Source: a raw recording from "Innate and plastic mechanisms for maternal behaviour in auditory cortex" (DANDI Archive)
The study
Isolated mouse pups emit ultrasonic distress calls, and virgin females can learn to retrieve them while co-housed with a mother and litter. The authors image calcium in excitatory or inhibitory neurons of female auditory cortex during pure tones, pup calls and tempo-morphed calls, asking how much sensitivity to pup calls is innate and how experience and oxytocin shape it.

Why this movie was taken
It is one of many recordings made to compare neurons across sounds and females with different pup experience; it was not chosen for what it shows. Mouse EV84 (C57BL/6) is a pup-experienced, co-housed virgin; right auditory cortex, in vivo. Two-photon imaging of a calcium indicator (type not recorded) in excitatory neurons; a cell brightens as calcium rises with firing. Pup calls with changed inter-syllable intervals were played, but sound times are not stored. The session name includes 61f, listed as a prototype call; its other numbers are unexplained. One grey panel, 232 frames, 0.256 s apart (59.14 s), from raw frames 47-280 of 2020. Running mean of 3 frames (0.8 s), slight smoothing, fixed contrast, gamma 0.7, enlarged 1.5-fold. Motion and bleaching are uncorrected; scale is not recorded; the picture may be rotated or mirrored. Brief events are blurred, and no change can be tied to a particular sound.

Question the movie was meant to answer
Does calcium in individual excitatory neurons change while morphed pup calls are played, and if so in which cells and when?

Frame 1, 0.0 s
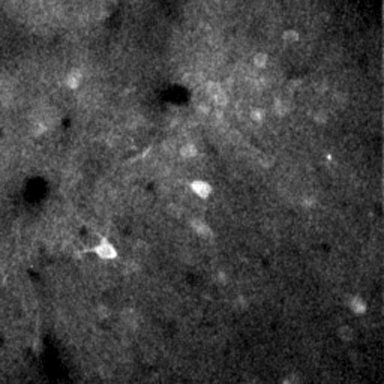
The excitatory neurons of this co-housed virgin's right auditory cortex receive sound-driven input from thalamus and from one another, kept in check by local inhibitory cells that are not labelled here. When such a neuron fires, voltage-gated channels admit calcium, the indicator brightens, and pumps and buffers then clear the calcium over roughly a second, so a cell reports bursts better than single spikes. The experiment varies the gaps between pup-call syllables to ask which neurons respond and how tightly they are tuned to the natural tempo.

At this moment most of the labelled cells sit near a dim baseline: faint somata, some ring-like because the indicator is probably largely kept out of the nucleus, barely stand out from the neuropil, the diffuse glow of dendrites and axons. Blood vessels cross the tissue as unlabelled dark gaps. Two neurons are far brighter, one with dendrites visible leaving its soma. They may be firing, but strong indicator expression or chronically high calcium is at least as likely, and a single frame cannot separate these. The cluster of dim cells beside the upper vessel is worth watching, since a transient rise and decay there would be the sign of activity.

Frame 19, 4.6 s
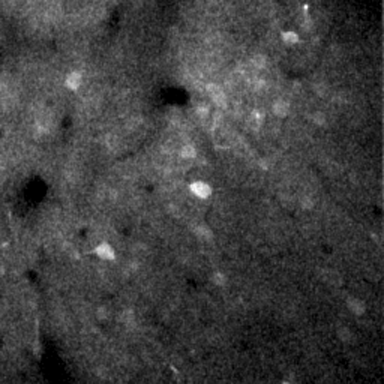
The neuron with visible dendrites was caught early in a calcium transient, so it was probably firing a burst rather than merely expressing a lot of indicator. By 0.8 s its soma and dendrites had brightened, lighting a long branch, and over the next four seconds the soma dimmed while the branches largely faded into the neuropil. The rise within a second and the slower fall fit rapid calcium entry through voltage-gated channels followed by extrusion and slow indicator unbinding. The decay outlasts the second I first suggested, perhaps because the burst was large or some firing continued.

Its bright neighbour barely changed, which favours high expression or chronically raised calcium there. The neuron near the lower right edge also faded, whereas one at the upper right brightened only near 4.6 s, beside a process that had lit up slightly earlier. Activity is therefore sparse and staggered across cells, but whether any of it was call-evoked cannot be told.

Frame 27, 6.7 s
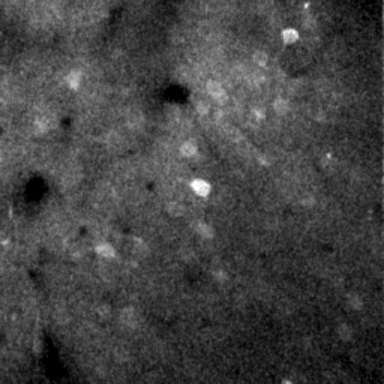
The neuron whose dendrites lit up earlier keeps returning toward baseline: its soma dims steadily through this interval and the process leaving it is lost in the neuropil by 6.7 s. No fresh rise interrupts the fall, so calcium is probably being extruded after the burst rather than renewed by strong firing. The bright neuron near the middle still holds its level.

The upper-right neuron is probably firing. Its first rise, at about 4 s, came while the tissue held still, and it brightens further after about 5.9 s. During this second step fine processes disappear, other somata become more clearly outlined and tissue features shift slightly together, so the focal plane has probably moved as well. Refocusing may therefore exaggerate the second step, but a nearby soma gains under a fifth over the same period while this cell gains nearly half, so calcium entry probably accounts for much of it. A small spot at the right, bright in the first second, is visible again by 6.7 s; it could be an active process or one back in focus. The cells beside the upper vessel show no clear transient.

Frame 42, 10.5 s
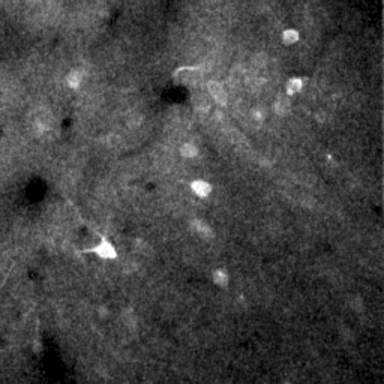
Three excitatory neurons fire in turn rather than together. The lowest neuron of the central column goes first: still dim at 7.9 s, its soma is bright by 8.7 s and then fades through 10.5 s, the fast calcium entry and slower clearance expected of a brief burst. As it fades, a second neuron, below the bright upper-right cell, lights up by 9.7 s and stays bright.

The neuron that burst at the start sinks almost to baseline by 9.7 s, then brightens sharply by 10.5 s, with its soma and at least two dendrites filled with signal. Action potentials probably spread back into those dendrites and open calcium channels there. Neighbouring somata keep their outlines and brightness, so a focus shift cannot explain this, and the repeat strengthens the burst interpretation. A curved process beside the upper vessel also lights up, its parent cell unseen, while nearby somata show no clear transient. The staggered onsets could reflect different tuning or spontaneous firing.

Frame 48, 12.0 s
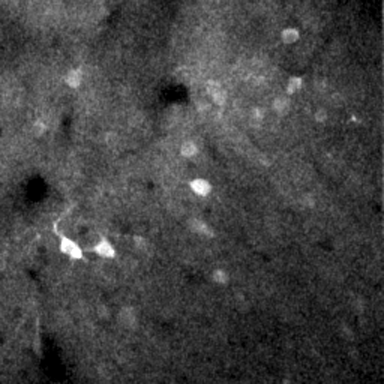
A previously silent excitatory neuron starts firing right beside the one that burst at 10.5 s. It is indistinguishable from neuropil until 11.0 s, shows a faint rim at 11.3 s, and is among the brightest cells by 11.8 s, with a bent dendrite filled toward the nearby vessel. The soma lights first as a ring around a darker centre, supporting the idea that the indicator is largely excluded from the nucleus. Its partner keeps its position and outline, so this is calcium entry rather than a focus shift.

The partner is already clearing calcium: its long dendrite fades by 11.3 s and its soma dims by 12.0 s. One of its processes reaches the newcomer's soma, but that does not show a synapse, and a lag near a second is far longer than the milliseconds of direct transmission. Separate inputs or slower network activity are likelier.

The curved process by the upper vessel and the second upper-right neuron fade too, so the active set keeps changing.

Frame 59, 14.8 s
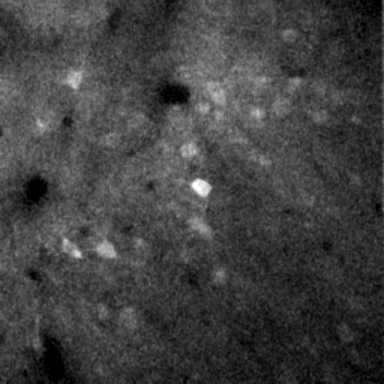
The two neighbouring neurons are now clearing calcium after their staggered bursts, and neither shows a renewed rise. The newcomer's bent dendrite shortens from view by 12.5 s and is largely lost by 13.1 s, while its soma dims gradually and is still above background at 14.8 s. Thin dendrites have more membrane per volume than a soma, so their pumps probably restore resting calcium sooner. As it dims, the newcomer's soma again looks patchy, brighter at its lower end, and its partner fades more gently from a burst that peaked earlier.

The upper-right neuron continues a smooth fall that began at about 10 s and is near its starting level by 14.8 s; the small bright spot at the right fades over similar frames. A small vessel changes shape and some somata beside the upper vessel look sharper by 14.8 s, so a focal shift may exaggerate the last part. A decline spread over more than four seconds, while nearby somata barely change, is better explained by calcium clearing after firing. The bright central neuron stays steady, still favouring high expression or chronically raised calcium.

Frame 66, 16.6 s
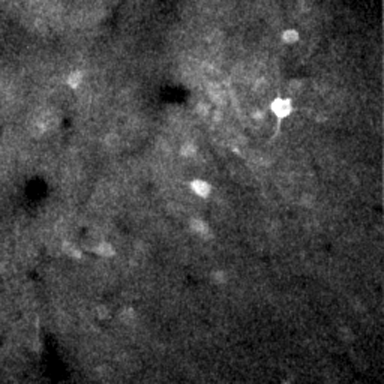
An excitatory neuron to the right of the upper vessel now fires what is probably a strong burst. Its soma is barely distinct from neuropil at 15.4 s, forms a ring by 15.9 s, and is intensely bright by 16.4 s, with a thin curved process and short stubs filling alongside. The process lights within about a quarter second of the ring, as expected if spikes open calcium channels in both compartments; whether it is dendrite or axon is unclear. The darker centre again fits an indicator kept out of the nucleus. The soma is near the display's ceiling at the end, so its true peak is hidden.

The upper-right neuron probably fires too: its signal doubles from about 15.6 s and peaks by 16.4 s, roughly half a second before its neighbour. A nearby vessel changes shape between 15.4 and 15.9 s, so refocusing may add to these rises, but other somata in view change by only a few percent, far too little to explain either. Two cells rising this close together could share input or coincide by chance. The two neurons that burst earlier keep dimming.

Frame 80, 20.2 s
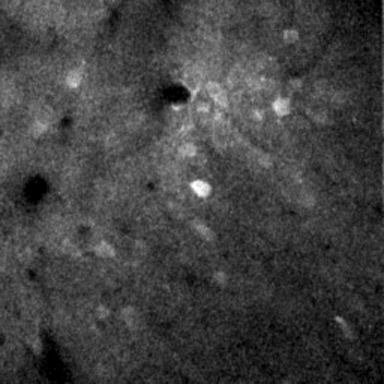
The neuron right of the upper vessel is clearing calcium after its burst. Its curved process shortens from view by 17.9 s, leaving only a faint stub, while the soma dims more slowly and is still above background at 20.2 s. This repeats the earlier pattern of thin processes recovering before the soma, as expected if membrane pumps work faster where there is less volume per area. No second rise interrupts the decay.

A new elongated structure near the lower right edge lights up at about 18.4 s, is clear by 18.9 s and fades a little by 20.2 s. It does not lie on the neuron that faded there in the first seconds but tapers onto a second, dimmer soma nearby, so it is probably an active process of that cell or one passing over it.

At 20.2 s a branched process and nearby neuropil brighten beside the upper vessel. Local dendritic or axonal calcium is possible, but the vessel's edge sharpens too, so refocusing may contribute. The upper-right neuron has been falling since about 16.4 s, consistent with clearance after its own transient. The bright central cell holds steady.

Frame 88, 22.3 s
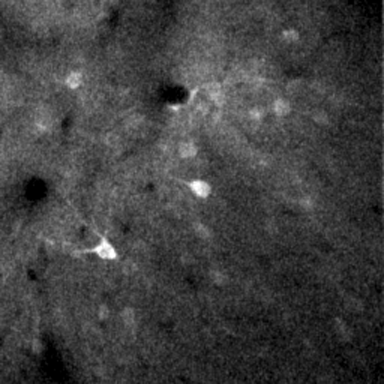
A left-hand excitatory neuron below the left vessel fires what is probably another strong burst. Its soma is a dim patch through 21.5 s, then is intensely bright by 22.0 s, with dendrites filled on two sides and a darker nuclear centre. Its soma and dendrites match the cell that burst at the start and at 10.5 s, so it has now fired three bouts ten to twelve seconds apart. The soma was already in view at that spot, so calcium entry explains this better than refocusing.

The processes hugging the upper vessel brighten by 20.5 s, peak near 21 s and fade by 22.3 s, while a thin branch running down past the soma below appears only briefly. They roughly triple in brightness while the cells around them keep their outlines, which strengthens the case for calcium in dendrites or axons that I left open at 20.2 s. Their parent cell remains unidentified.

The central bright cell gains a visible process without its soma brightening, which could reflect a small focal shift. The upper-right cell holds a level a little above its resting one.

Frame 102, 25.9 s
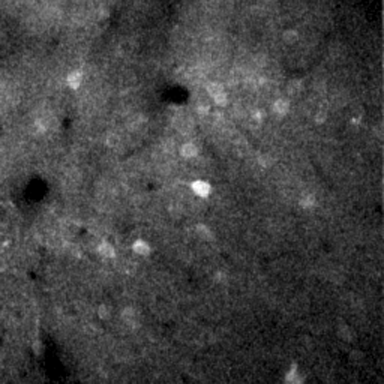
The left-hand excitatory neuron is clearing calcium after its burst while a third cell close beside it begins to fire. The first neuron's dendrites are mostly lost by 23.6 s, yet its soma still stands above background at 25.9 s, repeating the slower somatic recovery. The third cell blends into neuropil through 24.6 s, emerges at 25.3 s and is bright by 25.9 s. It lies on the side away from the left vessel, so it is not the newcomer of 12 s, which sits on the vessel side and stays dim. The left-hand partner has now been followed by one neighbour after about a second and by another after about three, which argues against a fixed relay; loosely shared network input or coincidence fits better. No dendrite is visible, perhaps because the burst is weaker or still building.

A neuron at the lower edge emerges by 24.1 s and brightens to 25.9 s, with a short process. A small spot near the right edge also appears, possibly an active process. The processes hugging the upper vessel fade by 24.1 s; calcium clearance is likely, though the vessel's outline also changes, so a focal shift may contribute.

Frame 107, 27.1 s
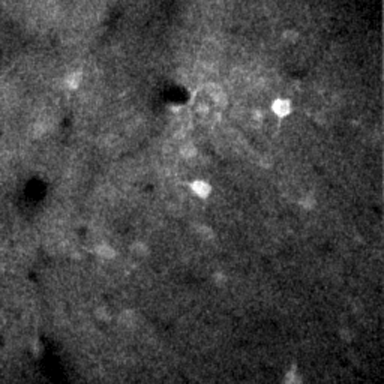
An excitatory neuron well to the right of the upper vessel fires what is probably a strong burst. Its soma is a dim ring through 26.4 s, brightens by 26.6 s and approaches the display ceiling by 27.1 s, while a thin process below it fills from about 26.9 s. Soma and process lie where the cell that burst near 16 s lay, so the same neuron fires again about eleven seconds later. Its continued climb after 26.6 s, while the bright central neuron holds steady, favours calcium entry.

The third left-hand neuron, the one away from the vessel, drops most of the way to baseline by 27.1 s, much faster than earlier somatic decays, while the partner beside it changes less. The tissue around the pair looks unchanged, so a brief burst with little accumulated calcium probably explains this better than defocus. Around 26.4-26.6 s several right-hand somata and a small spot also fade, and processes hugging the upper vessel reappear more weakly than before, so a small focal shift may contribute there. The lower-edge neuron stays bright, consistent with sustained calcium.

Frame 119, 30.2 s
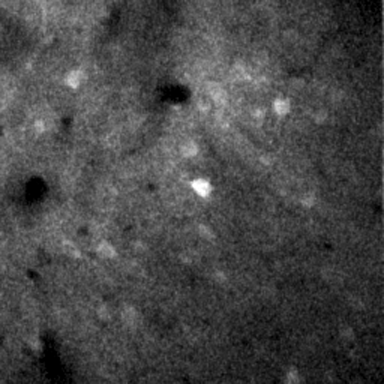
The excitatory neuron well to the right of the upper vessel stops strong firing and clears its calcium. Its soma dims steadily from near the display ceiling, mostly between 27.6 and 29.2 s, and is still above background at 30.2 s. The thin process below it fades by about 28.7 s, again ahead of the soma. The bright central neuron stays nearly constant, so most of this decline is probably real extrusion and indicator unbinding. No second rise interrupts it.

The lower-edge neuron also fades gradually, so its sustained calcium is ending. The process hugging the upper vessel is lost by about 28.7 s. That could be calcium clearance, but the vessel's outline changes too, leaving refocusing possible.

No soma shows a new strong burst, but from about 29.5 s the neuropil brightens across the whole field, by roughly a tenth at 30.2 s, and small spots and processes stand out above the left vessel. Neuropil signals pool many axons and dendrites (PMC5519560), so many fine processes are probably taking up calcium together. The dark vessels do not brighten, which rules out a general rise in illumination. The tissue also shifts slightly as this begins, so the mouse may have moved.

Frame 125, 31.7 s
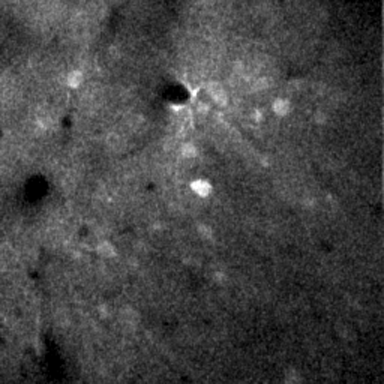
A field-wide calcium rise in the neuropil peaks at about 30.5 s and subsides by 31.7 s, while somata change much less. Many dendrites and axons were therefore probably active together for about two seconds, whether driven by sound, movement or a change of state. A tiny spot left of the steady central neuron brightens by 30.7 s, peaks near 31.2 s and fades, perhaps one process within that activity.

As it subsides, the branched structure hugging the upper vessel lights again. It is barely visible at 31.2 s, appears as a fork and a crescent against the vessel by 31.5 s, and is much brighter by 31.7 s, when thin branches run down toward the soma below. That soma hardly changes, so it is not evidently the firing parent. The vessel becomes rounder and a thin process appears beneath the upper-left cell, so refocusing may contribute, but the structure doubles within half a second while surrounding somata do not, which favours calcium in the processes. The vessel-wrapping shape could also fit an astrocyte endfoot, but only with off-target expression, since the indicator is meant for excitatory neurons. The lower-edge neuron keeps dimming, and no soma shows a clear new burst.

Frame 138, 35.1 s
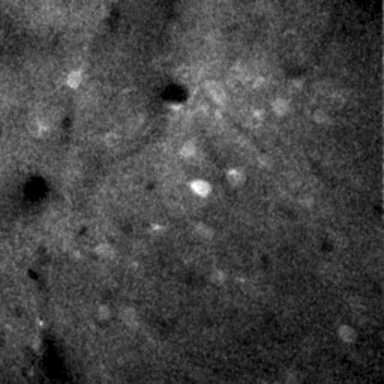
An excitatory neuron just right of the steady central cell begins a calcium rise, probably from renewed firing. It is a faint rim at 34.6 s and a clear soma by 35.1 s, brightest at its upper edge, with no obvious dendrite yet. A neuron near the lower right edge, the one beside the elongated process of 18-20 s, rises just before it, within about 0.8 s, and is a distinct outline by 34.6 s. Weak firing probably did this, though other right-hand somata sharpen over similar frames, so refocusing may contribute. A short process left of the central column also brightens by 35.1 s.

The vessel-hugging structure peaks near 32.3-32.8 s. Its descending branches fade first, then the fork, leaving a weak crescent. The vessel outline changes little during most of this decline, so calcium clearance gains support, although new fine processes near 34.6 s suggest some later focal shift. The seconds-long course without an active parent soma suits either neuronal processes or an off-target astrocyte endfoot.

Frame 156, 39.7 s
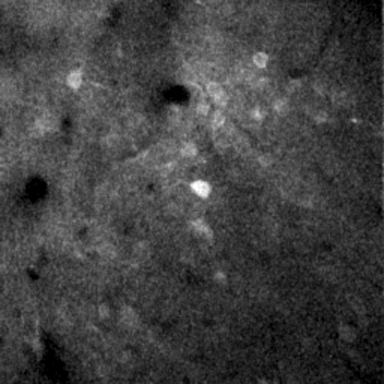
An excitatory neuron to the right of the upper vessel has probably just begun firing. Its soma blends into neuropil at 38.9 s and is a bright ring around a darker centre at 39.7 s, with no obvious dendrite yet. Somata nearby change much less, which favours calcium entry.

The neuron right of the steady central cell did not build into a strong burst: it dims by 35.8 s, is a faint remnant at 36.6 s and is lost by 37.4 s. Its calcium probably came from a few spikes and cleared quickly, though defocus could hasten the loss. The short process left of the column disappears by 35.8 s, and the lower-right neuron fades at a similar pace.

From about 38.1 s the soma below the steady cell brightens modestly. By 38.9 s fine processes appear around the column, and by 39.7 s somata beside the vessel are sharper. So many structures emerging together suggest a focal shift, although widespread weak dendritic or axonal calcium remains possible. The vessel-side crescent fades by 37.4 s.

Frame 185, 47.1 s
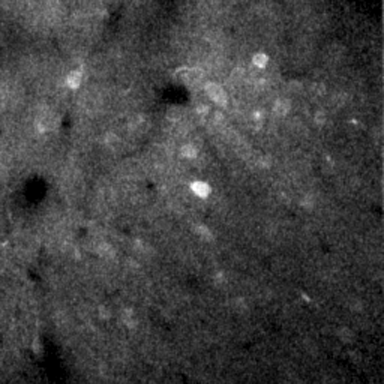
The excitatory neuron to the right of the upper vessel completes most of one calcium transient and probably starts another. Its soma is brightest at about 40.4 s, falls steeply by 41.5 s and is only modestly above background at 45.8 s, then is clearly bright again by 47.1 s. The steady central neuron holds its level throughout, so extrusion followed by renewed spike-driven entry is more likely than defocus. No dendrite is evident, perhaps because its branches lie outside the plane.

A winding, branched process right of the vessel-side cluster lights up at 42.2 s and is mostly gone by 43.5 s. Neighbouring somata change little, favouring brief calcium in an axon or dendrite whose parent cell is unidentified. The left-hand partner cell, quiet since its 22 s burst, rises weakly at about 45.8 s, probably from a few spikes. A short process running to the third left-hand neuron brightens just after it, peaking near 46.2 s, and both fade by 47.1 s.

The curved arc above the upper vessel, first seen at 10.5 s, returns from 45.8 s, while somata beside the vessel become sharper, so refocusing remains possible there. The separate fork and crescent stay dark. Scattered small spots come and go, probably active processes crossing the plane.

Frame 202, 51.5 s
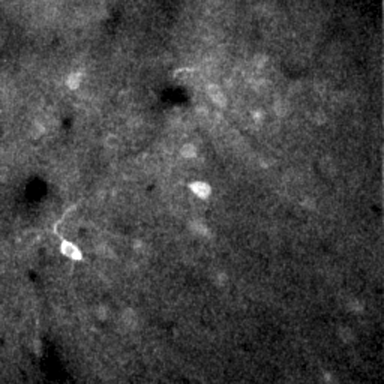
One of the paired left-hand excitatory neurons below the left vessel fires what is probably another strong burst. Its soma is lost in neuropil at 50.7 s and near the display ceiling by 51.5 s, as a bright rim around a dimmer nuclear centre, with a bent dendrite filled toward the vessel. Soma position and bend match the cell that followed its partner near 12 s. No partner burst leads directly into it this time, so the earlier order was not a fixed sequence. Neighbouring somata barely change, favouring spike-driven calcium entry over refocusing.

The neuron to the right of the upper vessel dims from 47.1 s and is approaching baseline by 50.9 s, completing its second transient. The neuron near the lower right edge that was fading at the start brightens by 47.9 s and fades over about two seconds, probably a smaller burst.

Thin processes beside the steady central cell show only near 50.7 s, without a somatic rise. The vessel-hugging arc is lost by 47.9 s and returns by 51.5 s; calcium or focus could explain either.

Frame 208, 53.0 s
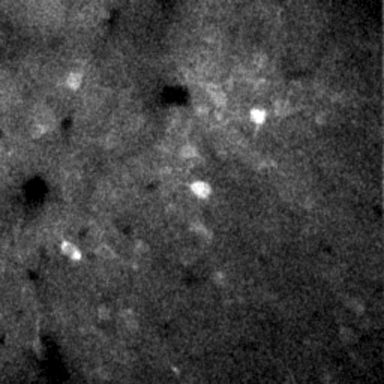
An excitatory neuron to the right of the upper vessel starts what is probably a strong burst as the left-hand neuron clears calcium from its own. The right-hand soma is a small dim spot through 52.2 s, begins to brighten at 52.5 s and is near the display ceiling by 53.0 s, when a short process below it has filled too. Neighbouring somata and the steady central neuron barely change, so spike-driven calcium entry explains this better than refocusing. It is not the cell that burst near 16 and 27 s, which also sent a process downward: that soma lies just beyond it from the vessel and stays dim. Any darker nuclear centre is no longer visible, perhaps because the signal is near the ceiling.

The left-hand neuron's bent dendrite fades from 52.0 s and is lost by about 52.5 s, while its soma dims more slowly and remains bright at its ends, again the faster recovery of thin processes. No partner burst follows. The vessel-hugging arc is lost by about 52.2 s with little change in the vessel, so calcium clearance is plausible, though a small focal shift could do the same.

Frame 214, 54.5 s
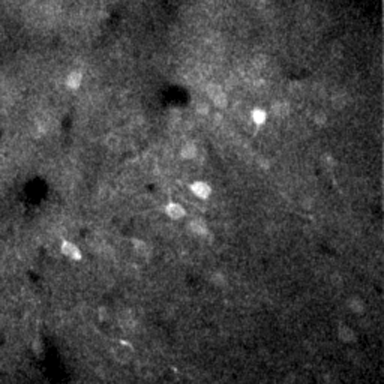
A previously silent excitatory neuron just below and left of the steady central cell probably begins a burst. It blends into neuropil through 53.5 s, is a faint ring by 53.8 s and a clear soma by 54.0 s, and it continues to brighten to 54.5 s as thin processes fill upward and to the left. The steady neighbour barely changes, so calcium entry best explains the rise. Somata beside the upper vessel become rounder and better outlined from about 54.0 s, however, so a small focal shift may have helped reveal it.

The neuron well to the right of that vessel stays near the display ceiling until about 54.3 s and eases slightly by 54.5 s, its downward process still filled. The left-hand neuron brightens again from 54.0 s, through either renewed firing or refocusing.

Two thin processes toward the right edge light up by 53.5 s, peak near 53.8 s and then fade, probably brief axonal or dendritic calcium from unseen parents.

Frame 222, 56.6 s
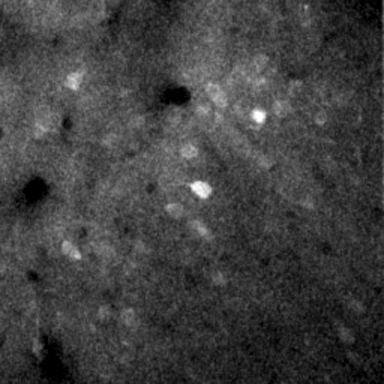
The excitatory neuron below and left of the steady central cell stops firing strongly almost as soon as it began, so its burst was probably brief. It is slightly dimmer by 54.8 s, has lost about half of its added signal and its fine processes by 55.3 s, and then fades more gradually to a faint soma by 56.6 s. The steady cell holds its level, which favours calcium clearance. However, the soma below narrows and the upper vessel lengthens, so a small focal shift may have hastened the fall.

The neuron well to the right of that vessel clears calcium more slowly: its downward process is lost by about 55.6 s while its soma remains bright at 56.6 s. The left-hand neuron also declines, without building on its rise at 54.0 s. A short lower-left process fades over two seconds, probably as local calcium clears. Thin processes beside the steady cell and near the right edge change without an evident parent burst, leaving calcium and focus unresolved. No soma shows a clear new burst.

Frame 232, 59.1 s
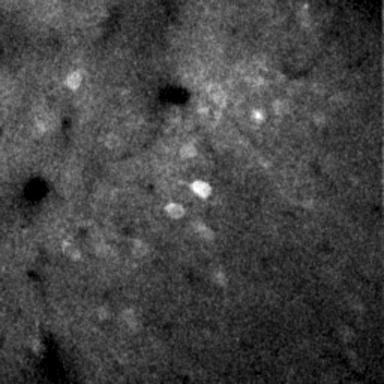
The excitatory neuron just below and left of the steady central cell fires again, probably a modest burst, about four seconds after its last. Its soma is faint through 57.9 s, is better outlined by 58.4 s and becomes a bright rim around a darker centre by 59.1 s, without the processes seen at 54.5 s. Many structures soften near 57.9 s, including the steady cell's process, so refocusing may explain the first recovery, but the further rise by 59.1 s exceeds any change in its neighbours and favours calcium entry.

Two earlier bursts are ending. The neuron well to the right of the upper vessel shrinks to a small bright core, and the left-hand neuron fades to two weak patches. A tiny spot beside the latter, seen at 57.1-57.9 s, is probably brief calcium in a process.

Across this minute, individual neurons show sparse, staggered and sometimes repeated transients; without sound times, call-evoked and spontaneous firing cannot be separated.

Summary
Excitatory neurons in this co-housed virgin's auditory cortex combine thalamic and local input under inhibitory control. When they fire, calcium enters and the indicator brightens; extrusion and indicator unbinding then dim it over seconds. Most cells stayed near baseline while a few burst in turn, as expected where sounds strongly drive under 5% of neurons at any instant (awake rat, PMC2214813). Three left-hand neurons were active: the partner cell at 0.8, 10.5 and 22.0 s, weakly at 45.8 s; its vessel-side neighbour at 11.8 and 51.5 s; and a third cell on its other side at 25.9 s. Right of the upper vessel one cell fired at 16.4 and 27 s, another at 40.4 and 47.1 s, and a third at 53 s. The upper-right neuron fired from 4 s and again at 16.4 s. A cell beside the steady central neuron rose at 54.5 and 59 s. That central neuron stayed bright throughout, suggesting high expression or raised resting calcium. Neuropil brightened across the whole field at about 30.5 s, with little somatic change.

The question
Partly. Calcium did change in individual excitatory neurons: the clearest somatic rises were the left-hand partner (10.5 and 22.0 s), its neighbour (11.8 and 51.5 s), the cells right of the upper vessel (16.4, 27, 40.4 and 53 s) and the cell beside the steady central neuron (54.5 and 59.1 s). These exceeded changes in nearby cells, so focus alone is unlikely. The upper-right neuron also probably fired: its rises far exceed those of nearby somata, and it shows similar transients in another recording of this same field. Focus shifts still blur the size of some changes. Without sound times or trial repeats, the movie cannot show whether any transient was evoked by morphed calls, which tempo was preferred, or whether experience mattered.

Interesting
1. The left-hand partner burst about every ten to twelve seconds early on, then showed only a weak rise at 45.8 s. This could reflect stimulus spacing, adaptation or spontaneous bouts. The bursts are fairly certain; a rhythm from three events is weak. Compare silent periods with time-stamped sounds across the full recording.

2. The partner was followed by one neighbour after about a second near 12 s and by a different one after about three seconds near 25.9 s, and the first neighbour fired without a preceding partner burst at 51.5 s. Loosely shared input is a guess, and coincidence is plausible. Motion-corrected correlations against shuffled data would test coordination; paired recordings or single-cell photostimulation would test connection.

3. Thin processes fell to half in roughly 0.5-1 s while their somata took about 1.3 s or longer, partly because some somatic peaks were clipped. Faster dendritic clearance is plausible, since a soma's larger volume slows its decay (PMC6664352). A fork and crescent hugging the upper vessel lit at 21, 27 and 32.5 s without an evident parent, while surrounding structure barely changed; calcium is likely, but neuronal versus astrocytic identity is unresolved. Volumetric imaging with a structural label and astrocyte staining would settle both.

4. The field-wide neuropil rise near 30.5 s came with a slight tissue shift, so movement, arousal or sound could have driven it. Tracking the mouse's movement alongside sound times would separate these.

